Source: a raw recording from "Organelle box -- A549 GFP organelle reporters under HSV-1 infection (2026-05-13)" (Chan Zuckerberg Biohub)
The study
Live A549 human lung adenocarcinoma cells, each well carrying one GFP-tagged organelle marker, are filmed uninfected or with mCherry-tagged herpes simplex virus 1 (HSV-1) at MOI 3.

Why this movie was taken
It is one of 16 fields of the LAMP1 marker in the infected well; 9 fields of an uninfected well (A3) serve as control. It was not chosen for what it shows. Four panels of one field: top left, GFP-tagged LAMP1 (lysosome marker), maximum projection that may not span the cells' whole depth; top right, label-free phase, one plane; bottom left, the virus's mCherry, which fills infected cells, one plane; bottom right, Hoechst (DNA), one plane. Spinning-disk confocal, 0.352 µm per pixel. Eight frames, 3 h apart, 0 to 21 h after virus was added; cells can move, divide or detach unseen between frames. Fluorescence is shown with gamma 0.7 and fixed contrast, and the brightest parts can saturate. Bleaching, drift and focus are not corrected. Fields of one well may overlap and are not independent replicates.

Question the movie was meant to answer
Do the LAMP1 signal, cell shape, nuclei and viral mCherry change over 21 h after HSV-1 is added, and if so when and in which cells?

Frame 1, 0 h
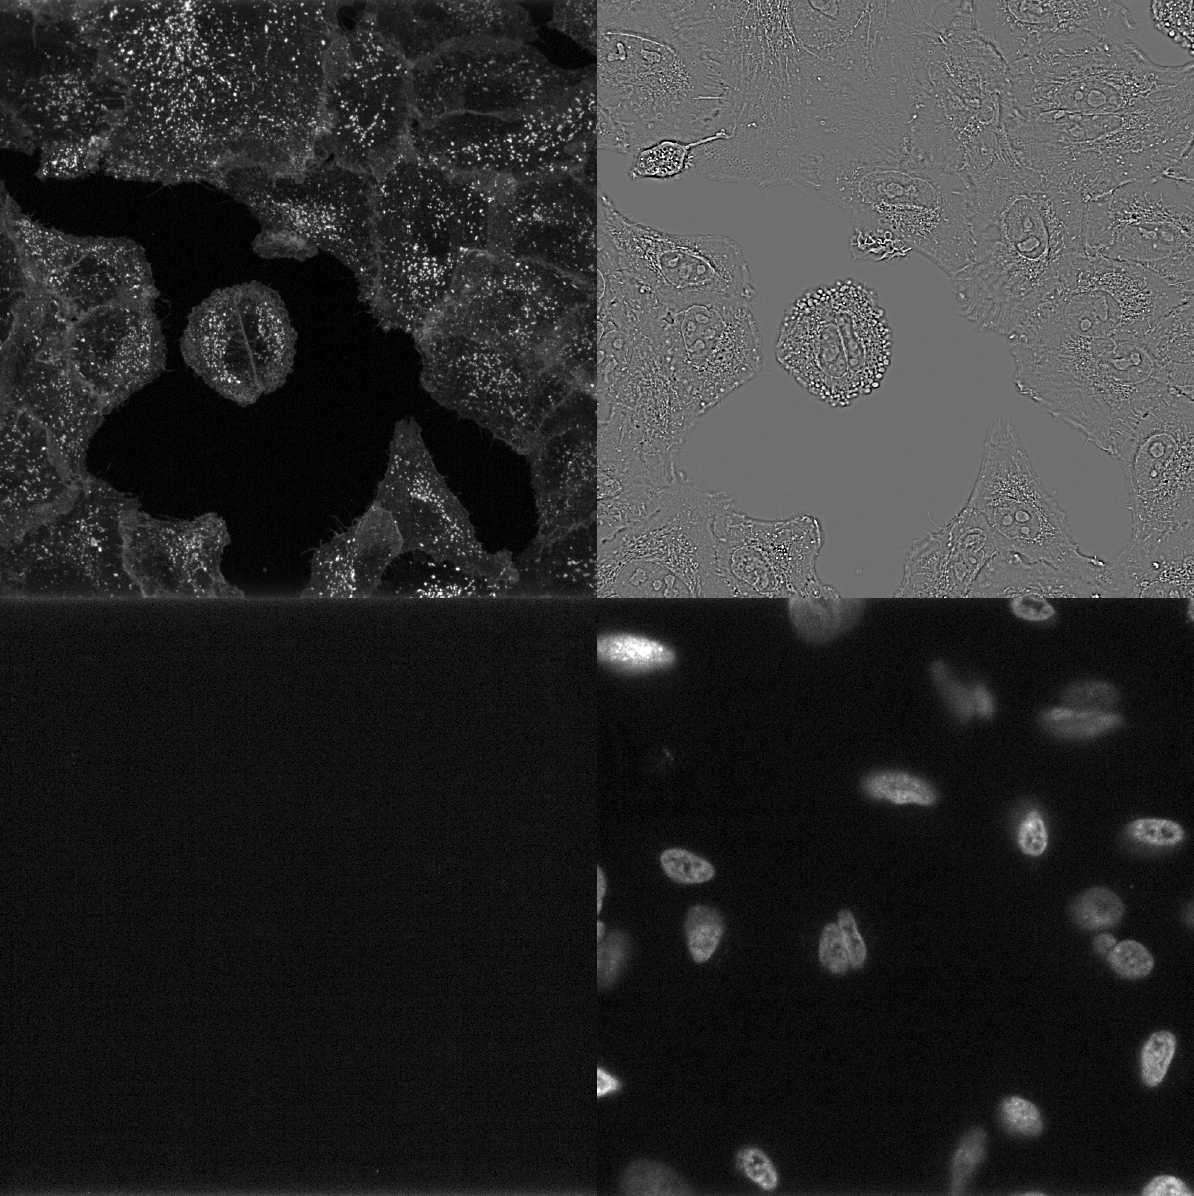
These A549 lung epithelial cells digest endocytosed and autophagic cargo in acidic lysosomes, whose limiting membrane carries the glycoprotein LAMP1. HSV-1 enters by fusion at the surface or from endosomes, sends its DNA into the nucleus, and takes over transcription, chromatin and membrane traffic. The experiment asks whether lysosome number and placement, nuclear structure and cell adhesion change as the virus expresses its genes, which mCherry reports only after new protein is made and matures.

At 0 h the cells are still in their pre-expression state. No cell shows mCherry above background, which does not exclude virus already bound or entering. LAMP1 marks many separate puncta, scattered or clustered near nuclei, and weakly outlines cell edges, probably from a plasma-membrane pool, perhaps enlarged by overexpression. Most cells are spread in sheets around a cell-free gap, with oval nuclei, textured chromatin and visible nucleoli.

Within the gap sits a compact island with two abutting nuclei and a LAMP1-lined boundary between them, probably recent daughters; its rim is crowded with vesicles or blebs. One nucleus is unusually Hoechst-bright, and a shrunken body with almost no in-plane DNA signal is probably a dying cell or remnant. These differences predate viral expression, so they cannot be credited to it.

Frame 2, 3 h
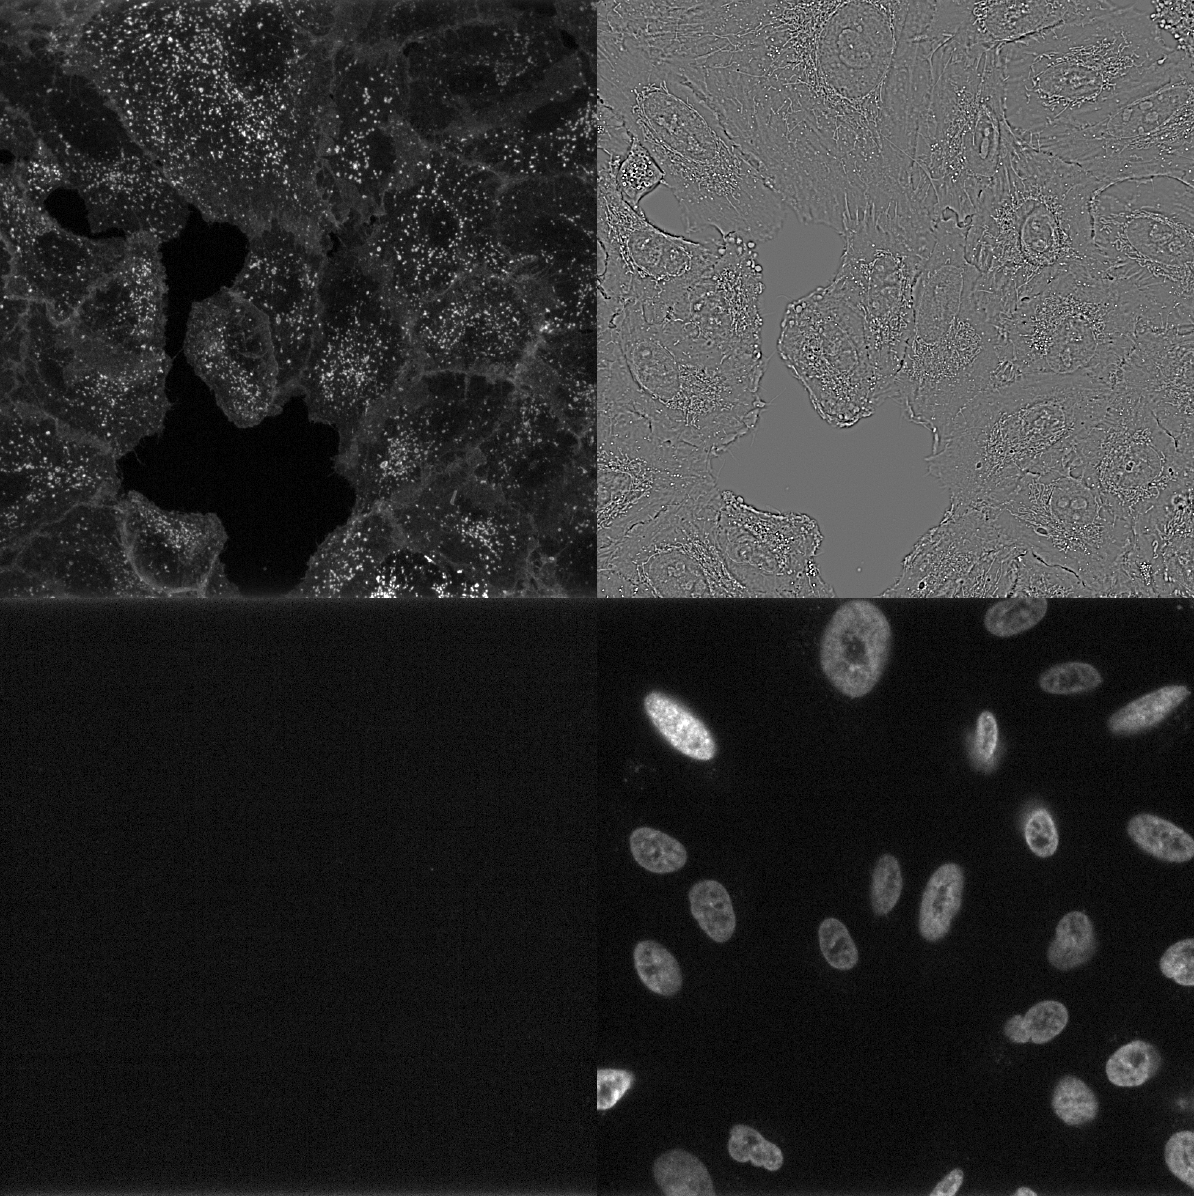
The cells are still behaving as a healthy, motile epithelium: they have spread and migrated into open substrate, shrinking the gap to a few pockets. Such closure within 3 h fits lamellipodial crawling and spreading after plating or division, and needs no viral explanation. The compact island has loosened into what appear to be two flatter cells, one now touching the sheet. Their nuclei have separated and the blebbed rim is largely gone, which supports recent daughters re-spreading after division.

Infection remains silent by mCherry. In other HSV-1 infections, immediate-early genes are often active by 3 h, so expression may have begun below detection or before the fluorophore matured. Nuclei keep textured chromatin and nucleoli; their sharper outlines may reflect focus as much as flattening. LAMP1 remains in many separate puncta, spread through the flattened cells, with no clear collapse or swelling. The Hoechst-bright nucleus persists intact, and a nucleus with a small attached lobe resembles one present at 0 h.

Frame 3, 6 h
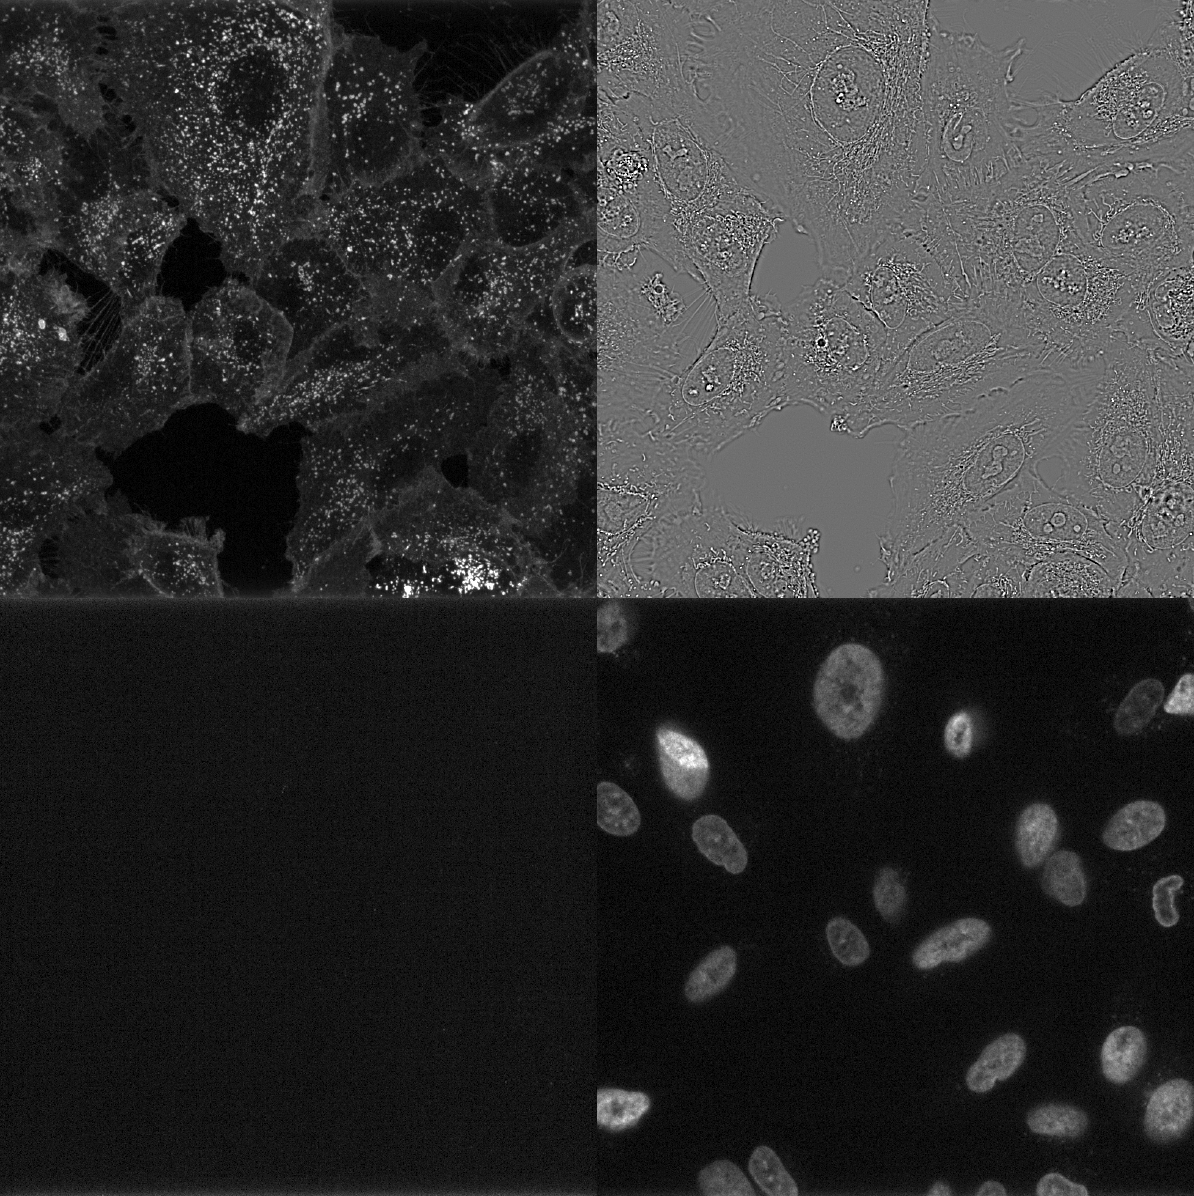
The epithelium is now remodelling in both directions: migrating cells have bridged the former channel, splitting one gap into two, while others have pulled back, opening new bare areas. LAMP1-marked threads, probably retraction fibres, cross some of these spaces. Early viral rounding could contribute, but most cells remain flat and attached, so ordinary motility explains this equally well.

mCherry is still undetectable. In other HSV-1 infections DNA replication is often under way by about 6 h, so nuclei may change before the reporter appears. Several nuclei look smoother and dimmer, and one is kidney-shaped with Hoechst concentrated at its rim. This could be early chromatin margination by replication compartments, but a folded or obliquely sectioned nucleus would look similar. The Hoechst-bright nucleus now has a sharply divided bright and dim half, perhaps because two nuclei overlap.

Lysosomes remain mostly separate puncta. The cell with large, bright LAMP1 clusters already had them at 3 h; they now look denser, but no field-wide response has emerged.

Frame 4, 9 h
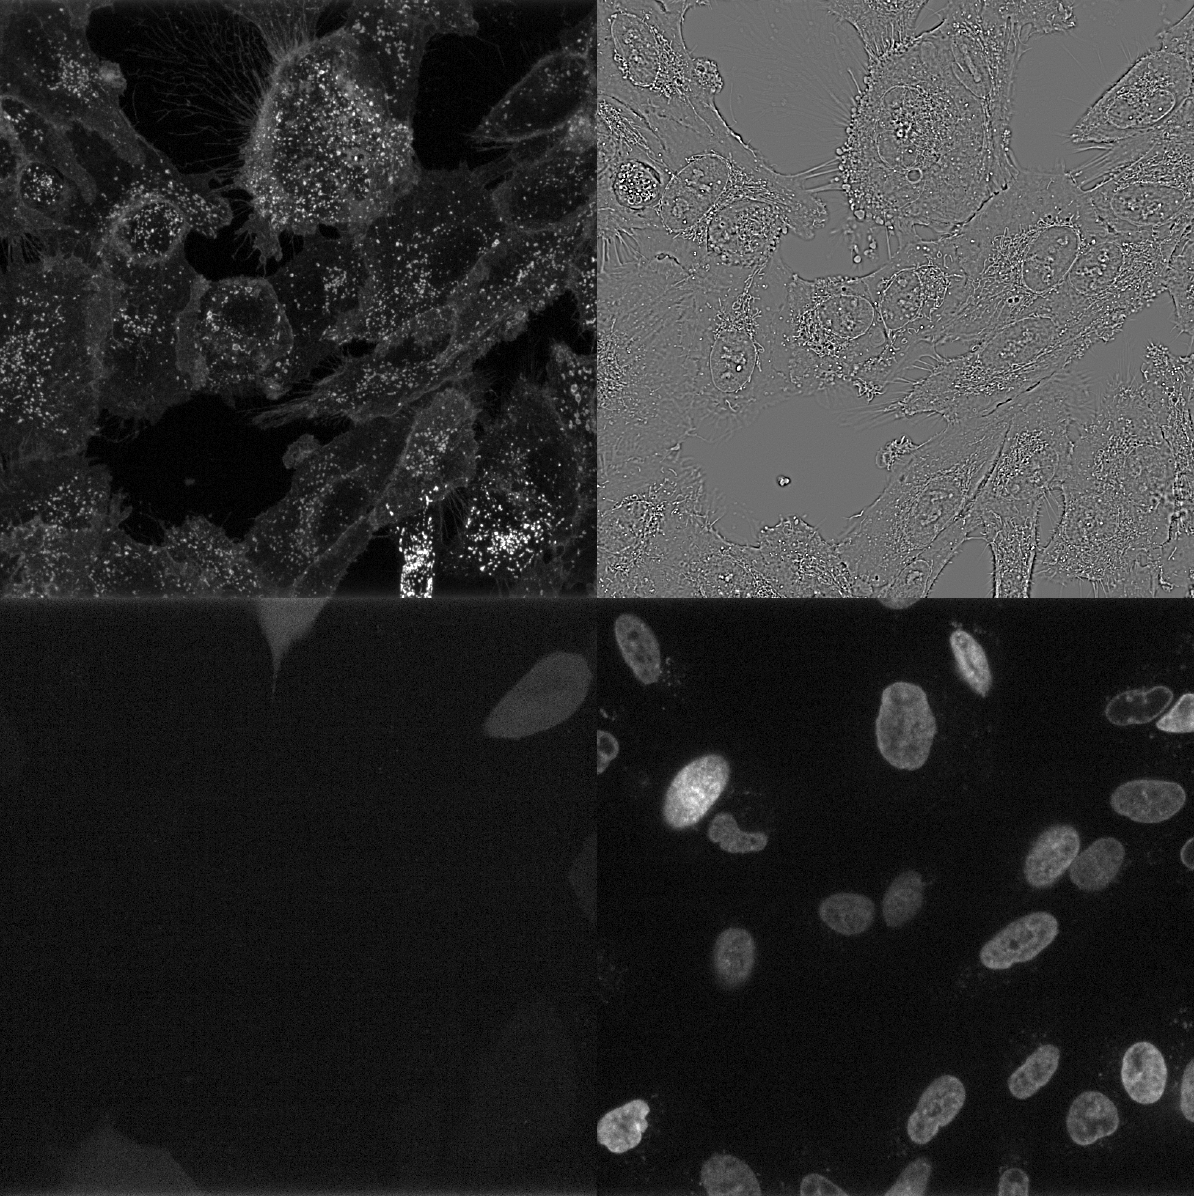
Viral gene expression has become detectable in a minority of cells, and their nuclei are changing with it. mCherry now fills one cell at the top edge and another, smooth-edged cell beside the upper gap, with fainter signal in several others. The second cell's nucleus, dim and smooth at 6 h, is now nearly hollow, with Hoechst confined to a thin rim and a few clumps, and its nucleoli are no longer visible in phase. Hollow nuclei also lie within faint mCherry at both side edges; one is probably the kidney-shaped nucleus from 6 h, which strengthens the margination reading. Viral replication compartments are probably expanding and pushing host chromatin outward, as reported between 6 and 11.5 h in other cells [PMC6832731]. Onset differing by more than 3 h between cells is also usual [PMC5671993].

Retraction is not confined to reporter-positive cells. The large central cell, without clear mCherry of its own, has shrunk from its neighbours, leaving many LAMP1-lined retraction fibres. Silent infection, a response to its neighbours or ordinary motility could explain this. Its LAMP1 puncta look denser, as expected when a cell contracts. The smooth-edged cell has instead lost roughly half its visible LAMP1 puncta since 6 h, a possible first lysosome change, although it also shrank.

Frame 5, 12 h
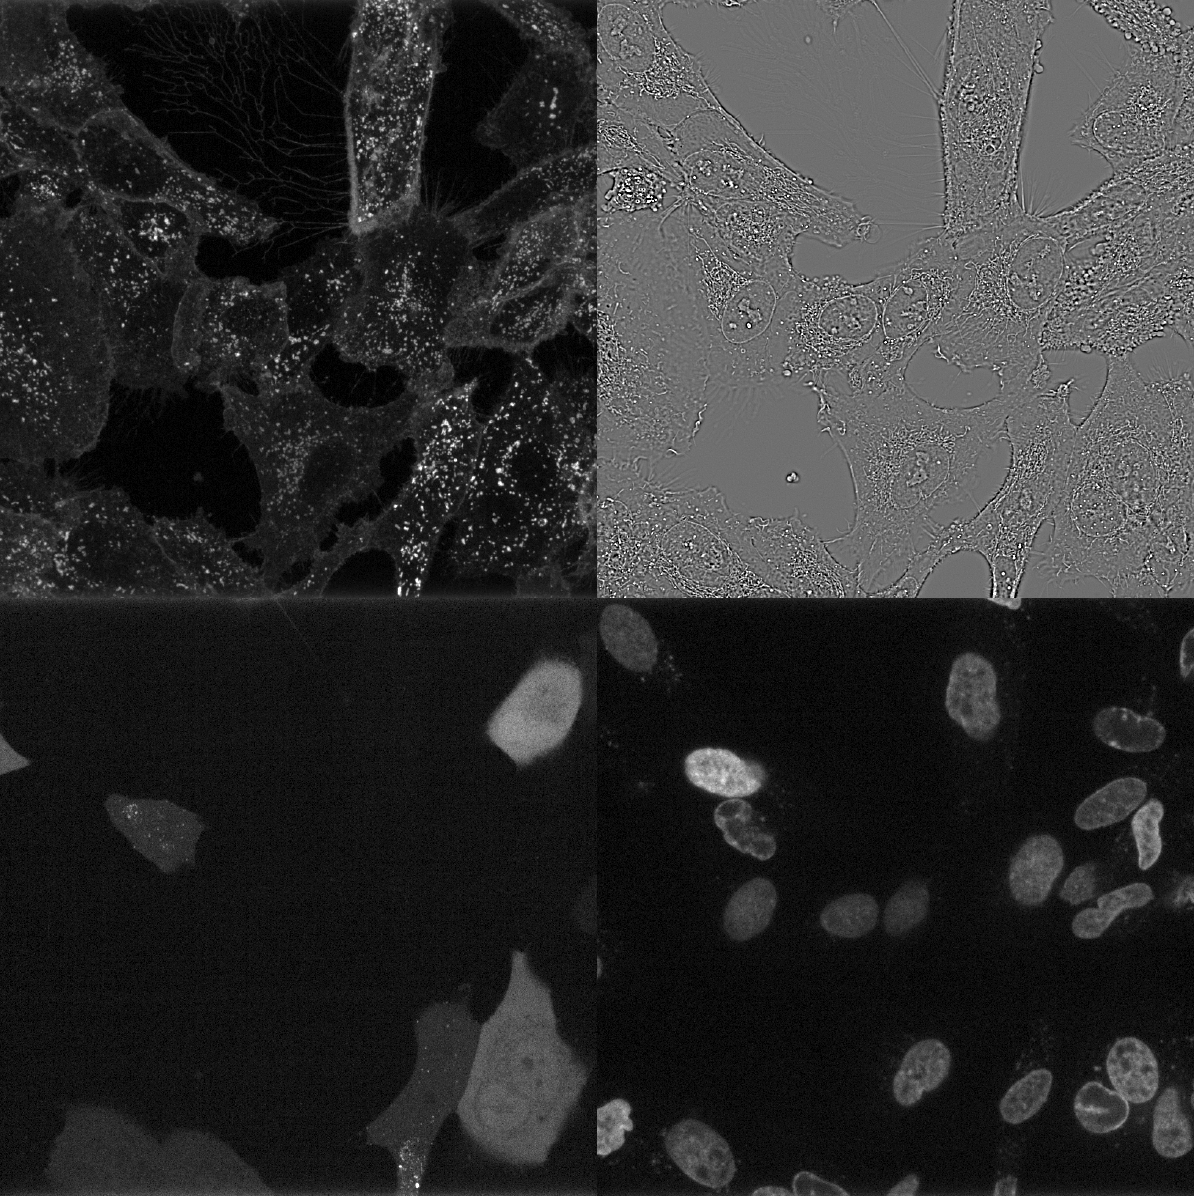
Viral expression is spreading and intensifying cell by cell. mCherry has brightened strongly in the smooth-edged cell beside the upper gap, which has shortened and kept its hollow nucleus, and in a large lower-right cell that was barely positive at 9 h. That cell covers two touching nuclei: one is reduced to a rim with a bright bar, probably chromatin squeezed between replication compartments, while the other is still textured. A newly positive cell at left overlies a kidney-shaped nucleus that has become hollow and lobed.

Lysosomes have begun to gather in some expressing cells. In the smooth-edged cell the scattered LAMP1 puncta of 9 h are now a short row of large clumps beside the nucleus, so lysosomes have probably clustered or fused. The large cell does the opposite: it stays well spread and its clustered puncta are dispersed, perhaps because it flattened. In its elongated neighbour, mCherry puncta gather in the same end as bright LAMP1 puncta but coincide with them only partly, so lysosomal mCherry is possible, not shown; still brighter LAMP1 gave none at 9 h, arguing against bleed-through.

The large, still-negative central cell moved sideways and elongated, leaving branched retraction fibres, which favours motility over rounding. The earlier top-edge positive cell has left the field, its fate unknown.

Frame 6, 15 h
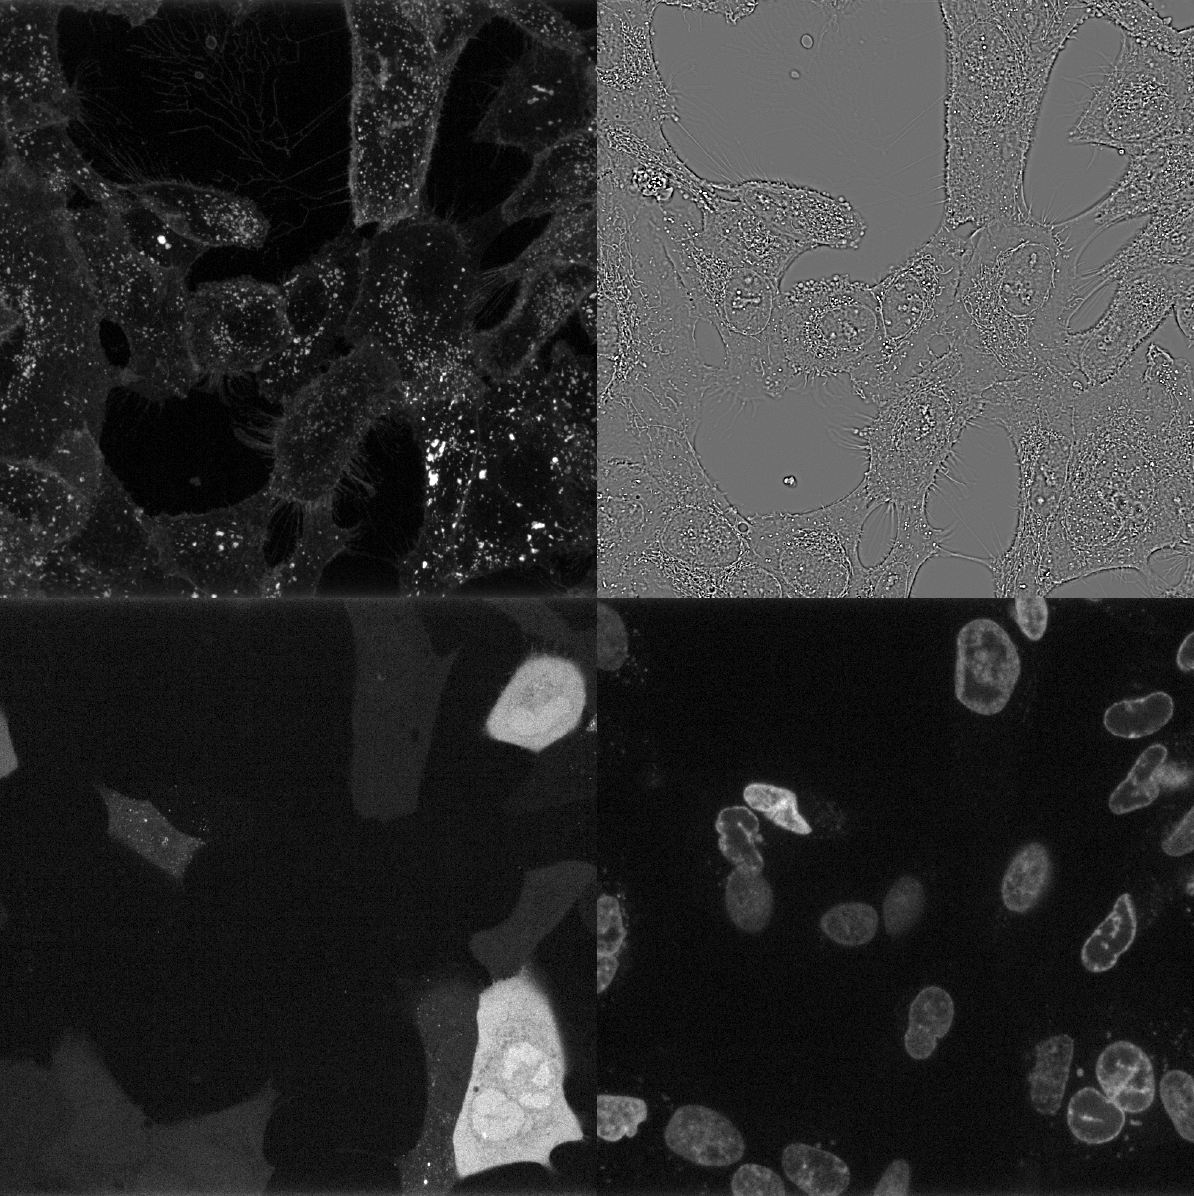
The infection has moved deeper into late nuclear remodelling. In the large lower-right cell mCherry has risen sharply and now also concentrates in lobes within its two nuclei, both now marginated. The lobes match where Hoechst is excluded, so viral replication compartments have probably opened chromatin-poor space that the reporter enters, while host DNA is squeezed into rims and bars. The two nuclei suggest a binucleate or fused cell, though overlap is possible.

The large migratory cell, negative at 12 h, now shows faint mCherry throughout, and its enlarged nucleus has a rim around a central chromatin clump. Its earlier retraction therefore probably occurred during silent infection, though that does not show the virus caused it. A cell above the brightest one is also newly positive.

LAMP1 clumping has spread among expressing cells. Large clumps have formed in and beside the brightest cell, the left positive cell has gathered its puncta into two, and the smooth-edged cell keeps its row. The migratory cell still has many small puncta, so the response varies. Lysosome clustering, fusion or swelling could each produce it.

The Hoechst-bright nucleus looks angular and about a third smaller in plane without growing brighter, which fits tilting or squeezing better than condensation. The bilobed-nucleus cell has contracted while still reporter-negative.

